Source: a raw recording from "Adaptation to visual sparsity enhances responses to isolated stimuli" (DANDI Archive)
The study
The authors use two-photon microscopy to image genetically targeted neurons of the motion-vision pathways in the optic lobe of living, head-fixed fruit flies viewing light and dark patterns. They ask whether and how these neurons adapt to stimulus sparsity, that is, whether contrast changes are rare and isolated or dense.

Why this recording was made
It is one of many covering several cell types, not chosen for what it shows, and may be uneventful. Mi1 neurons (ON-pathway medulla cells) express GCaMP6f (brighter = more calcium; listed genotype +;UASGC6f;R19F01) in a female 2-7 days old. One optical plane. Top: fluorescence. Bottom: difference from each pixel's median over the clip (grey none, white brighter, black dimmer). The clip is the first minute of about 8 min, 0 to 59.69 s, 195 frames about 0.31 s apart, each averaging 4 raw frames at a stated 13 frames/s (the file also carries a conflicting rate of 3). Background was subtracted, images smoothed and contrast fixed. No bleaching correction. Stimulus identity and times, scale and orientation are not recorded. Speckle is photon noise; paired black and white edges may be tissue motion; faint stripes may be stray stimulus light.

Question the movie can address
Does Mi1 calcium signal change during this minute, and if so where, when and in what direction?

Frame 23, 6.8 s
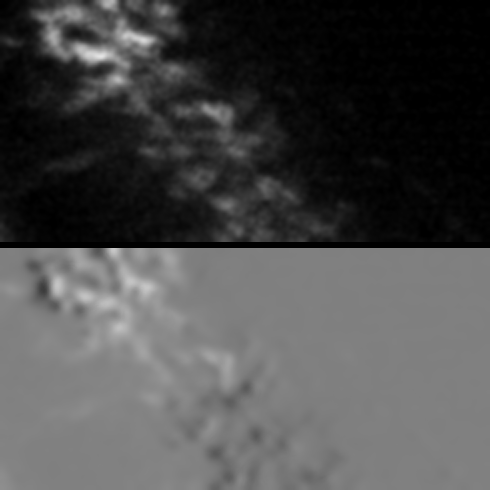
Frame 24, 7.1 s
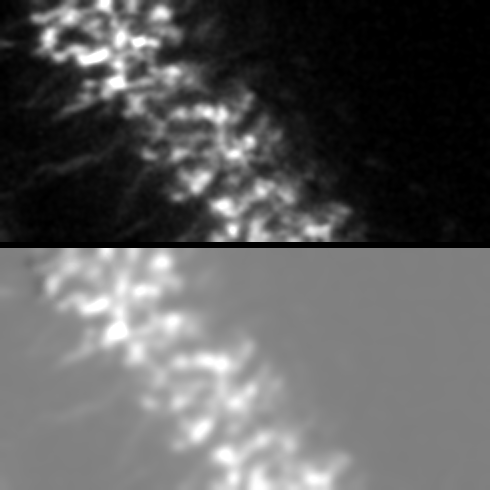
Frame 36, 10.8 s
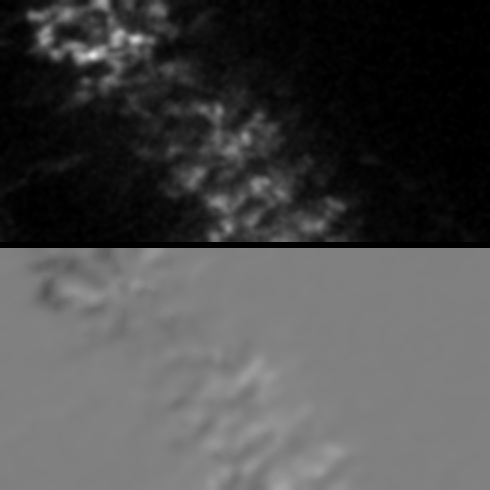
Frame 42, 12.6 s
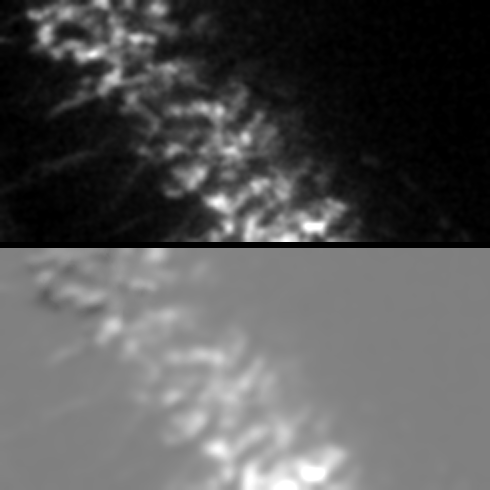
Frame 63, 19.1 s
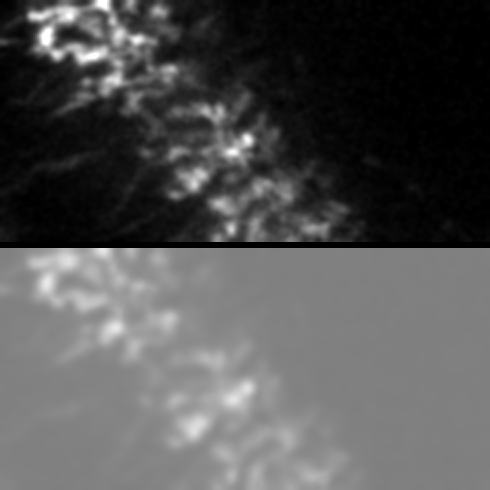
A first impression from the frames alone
Alternating intervals differ by column, as if a stimulus sweeps back and forth and the ring views near the middle of its path. Seen in frames and notes: the nine broad rises alternate ring-first and far-end-first, and array peaks are alternately about 5.5-5.8 and 6.5 s apart. The ring's own peaks are more evenly spaced (25.2, 31.4, 37.2, 43.7, 49.5, 55.7 s, about 5.8-6.2 s, with 6.5 s once). The far end's events are more uneven (strong at 24.9, 31.4, 36.9 and 43.7 s). Inference: an edge or bar reversing along one axis reaches a column at equal intervals only at the middle of its path, and the inequality grows with distance from it. The inequality would then act as a retinotopic coordinate for each arbor, readable without a stimulus file. Frame time is 0.31 s, so the differences are only one or two frames.

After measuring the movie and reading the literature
Fly neurons time an alternating two-way sweep
In two of the three Mi1 recordings opened, a row of fly visual neurons lights up first from one end and then from the other, so the gaps between flashes change smoothly along the row, as expected if an edge or bar crosses the fly's view in alternating directions.

The decisive test, a stimulus log or mapped receptive fields, could not be made; neither is in the record. What follows separates the timing that is seen from the sweep that is inferred.

Mi1 neurons report brightening at neighbouring points of visual space in neighbouring columns. An edge crossing the view should light them in order, and an edge crossing the other way should flip that order. Each column would then see unequal gaps between successive events, changing steadily along the array.

That is seen. By half-maximum onset, 9 of 9 rises between 7 and 56 s alternate between ring-first and far-end-first; by centroid it is 8 of 9, the first event being flat. Every second event recurs after 12.1-12.2 s. The long-minus-short interval grows from about 0.3 s at the ring to 1.5 s at the far end, in 4 of 4 cycles and with positive values in 49 of 49 coarse blocks. The clip averages four raw frames into 0.31 s steps, yet simulated simultaneous events so sampled gave a spurious slope of only 0.03 s SD, against 1.29 s measured. Registration and exclusion of saturated pixels left the slope at 1.37 and 1.31 s. Being one minute of eight, the excerpt cannot show whether it persists.

A second subject, rec_16123727, shares the rhythm, alternating in 9 of 9 events with slope 1.65 s, or 1.76 s registered. The third Mi1 movie and the L3 movie have other rhythms; their near-2-s series gave no consistent gradient, though L3 is noisy. The claim therefore covers two Mi1 recordings, not Mi1 cells or other cell types generally.

The likeliest cause is a stimulus sweeping in alternating, roughly opposite directions. Opposite delay signs rule out fixed latency as the main cause, and a schedule shared by two subjects argues against spontaneous waves. Two parts of the first reading remain unproven. The ring is merely nearest to equal intervals: its fitted asymmetry is 0.34 s (0.28-0.40, from four cycles), with zero outside the array. And a single reversing object is not distinguished from separate opposite trials; delays of 0.21 and 0.43 s in the two directions speak against exact mirror reversal (p=0.005, nine events).

The source paper was not found; only its abstract was read. The nearest opened paper maps zebra finch wulst with back-and-forth bars, reading position from response phase. Left as new is only a practical use: ordering columns along one axis in data lacking a stimulus file. The finding is ordinary stimulus timing across a retinotopic array.

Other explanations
1. Separate one-way sweeps in alternating directions rather than one reversing object: within the favoured class about 0.7 against 0.3. This split is a judgement; spacing fits both. Unequal delays argue against an exact mirror reversal at constant speed and latency, but differing axes or latency could cause them.
2. Full-field flashes with fixed local latency: about 0.03. Predicts the same delay sign for A and B; signs reverse. A small common component (ring later by about 0.1 s per 400 px) may be latency.
3. Spontaneous alternating waves: about 0.03. A second subject on the same schedule argues against.
4. Tissue motion or raster delay: about 0.02. Motion up to 5.7 px occurs near onsets in the main movie, so it is not excluded by inspection, but registration leaves the slope unchanged. Raster delay has one sign and stays below 0.08 s per raw frame (inference).
5. Frame averaging, sampling or noise: below 0.01.
6. Unlisted causes: about 0.02.

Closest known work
Nearest: PMC4854416 (passages opened): zebra finch visual wulst mapped with bars moving back and forth, response phase giving retinotopy, and receptive fields estimated by combining four sweep directions. Same: position read from response timing to sweeps in opposite directions. Differs: bird, intrinsic imaging and electrodes, known stimulus, no interval asymmetry in the passages read.
PMC8371135 (passages opened): Drosophila Tm9 and Tm4 receptive fields from ON and OFF bars in two orientations. Same: bars localise medulla neurons. Differs: other cells and no opposite-sweep intervals in passages read.
PMC13211874 (passages opened): Mi1 GCaMP6f, transient light-onset responses and receptive fields from noise bars. Same cell and indicator; different method.
PMC8658541 (passages opened): tomographic receptive fields; no matching passage seen.
That opposite sweeps separate position from delay is recalled as standard mapping logic, not verified in an opened paper. What is left as new: only its use on Mi1 data without a stimulus file.

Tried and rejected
Rejected causes: frame sampling (simulation), motion (registration), saturation (pixels excluded), choice of timing measure for the asymmetry (half-maximum, 30%, centroid), and a fixed latency map (signs reverse). The method's built-in bias was checked on near-2-s series in two movies; the L3 one is noisy. Rejected claims: ring exactly at mid-path; exact mirror reversal; intervening OFF-edge responses, since folding at 12.13 s showed no clear extra peak. Measurements against: first A event flat by centroid and at block level; centroid slopes for A vary from -0.04 to 0.34; 1 of 62 blocks in rec_16123727 is not positive.

